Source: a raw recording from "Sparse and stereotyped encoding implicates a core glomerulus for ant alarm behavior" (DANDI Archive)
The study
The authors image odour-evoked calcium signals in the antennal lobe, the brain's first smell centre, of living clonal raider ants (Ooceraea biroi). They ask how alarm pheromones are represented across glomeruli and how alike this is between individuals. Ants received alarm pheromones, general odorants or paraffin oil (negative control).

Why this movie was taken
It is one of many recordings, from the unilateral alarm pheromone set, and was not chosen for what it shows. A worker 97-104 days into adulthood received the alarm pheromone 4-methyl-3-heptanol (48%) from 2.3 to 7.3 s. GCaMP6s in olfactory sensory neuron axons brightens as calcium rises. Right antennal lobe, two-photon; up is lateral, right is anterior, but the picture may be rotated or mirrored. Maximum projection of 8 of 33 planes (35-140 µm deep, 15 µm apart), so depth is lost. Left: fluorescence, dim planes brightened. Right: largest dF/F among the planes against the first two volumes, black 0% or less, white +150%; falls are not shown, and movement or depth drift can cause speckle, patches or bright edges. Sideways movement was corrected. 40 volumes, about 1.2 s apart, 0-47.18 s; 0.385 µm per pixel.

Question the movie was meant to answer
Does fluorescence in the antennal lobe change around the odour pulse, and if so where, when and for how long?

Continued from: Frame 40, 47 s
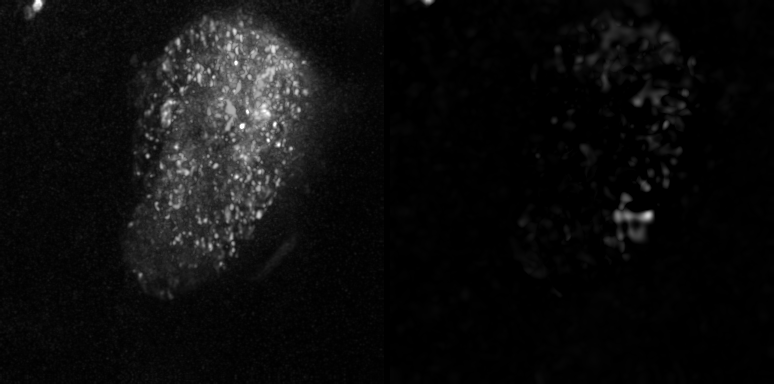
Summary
Sensory neurons on the antenna send axons into the antennal lobe. In insects generally, neurons sharing a receptor converge on one glomerulus, so an odour is represented by which terminals gain calcium. At 0 s the terminals show only faint, scattered dF/F. A ring-like patch in the rounded part rises at 4-5 s, holds through 10 s, weakens by 16 s and is indistinct at 19 s. The main event is a central group of terminals. Its angular half and a linked punctum switch on at about 7-10 s, peak around 13-22 s (nearly +100% in the angular half) and fade slowly to about +15-20% by 47 s. The half nearer the lobe's middle swings far more: weak at 25-27 s, strong at 29-31 s, weak at 34-36 s and 40 s, strong at 41-46 s, gone at 47 s. A looped bar near the tapered end comes and goes, as at 19, 31 and 47 s. Puncta, the outside strand and a distant bright body change in many of the same steps, so movement in depth probably causes these swings. Most of the lobe shows no steady rise.

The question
Yes, probably. One small central site responds, beginning about 5-7 s after the pulse started, around its end, and lasting some 20 s or more above half its peak, with a remnant to the end. Two other recordings from this ant, one with the same odour and one with 4-methyl-3-heptanone, show a response at the same place with a similar slow course, and steadier recordings from other ants show foci with comparable delay and duration. The fluorescence there also brightens, and the angular half and punctum do not follow the lobe's movement closely. Sparse responses are expected: in related work only a small fraction of about 500 glomeruli respond to alarm pheromones [PMC11265976]. Exact amplitude and end time remain uncertain. The ring-like patch is a weaker candidate because it rises as tissue shifts and sooner than the clear responses elsewhere. The bar's returns without another pulse argue against a response there, and other responses may be hidden by movement. No paraffin oil trial was compared, so air flow is not excluded as a trigger.

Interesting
First, the central site responds for far longer than the 5 s pulse. Lingering pheromone at the antenna or in the tubing is the likeliest cause, with slow receptor neurons as an alternative; confidence in a real response is fairly high, in its cause low. Measuring odour clearance and recording from the antenna would separate these.

Second, the central focus sometimes looks hollow, in this recording and in the same ant's other trials, so it is probably one glomerulus with terminals crowding its rim, or two adjoining ones. It answers both alarm compounds in this ant; a glomerulus with that breadth is known in this species [PMC11265976], but a depth map is needed to name it. The ring-like patch could be another glomerulus: the ketone trial shows a similar ring nearby, rising later, but the second trial with this odour does not. Repeated pulses, paraffin oil and a calcium-insensitive fluorophore in the same axons would test both.

Third, the tissue repeatedly shifts, probably unevenly, because the bar and outside strand sometimes oppose each other and sometimes rise together (18, 45 s). I am confident of movement but not its cause: muscle contraction or haemolymph pumping are guesses, and puncta already rearrange before the pulse, so the odour is not needed for it. Filming the body and comparing with paraffin oil trials would show whether the odour adds to it.

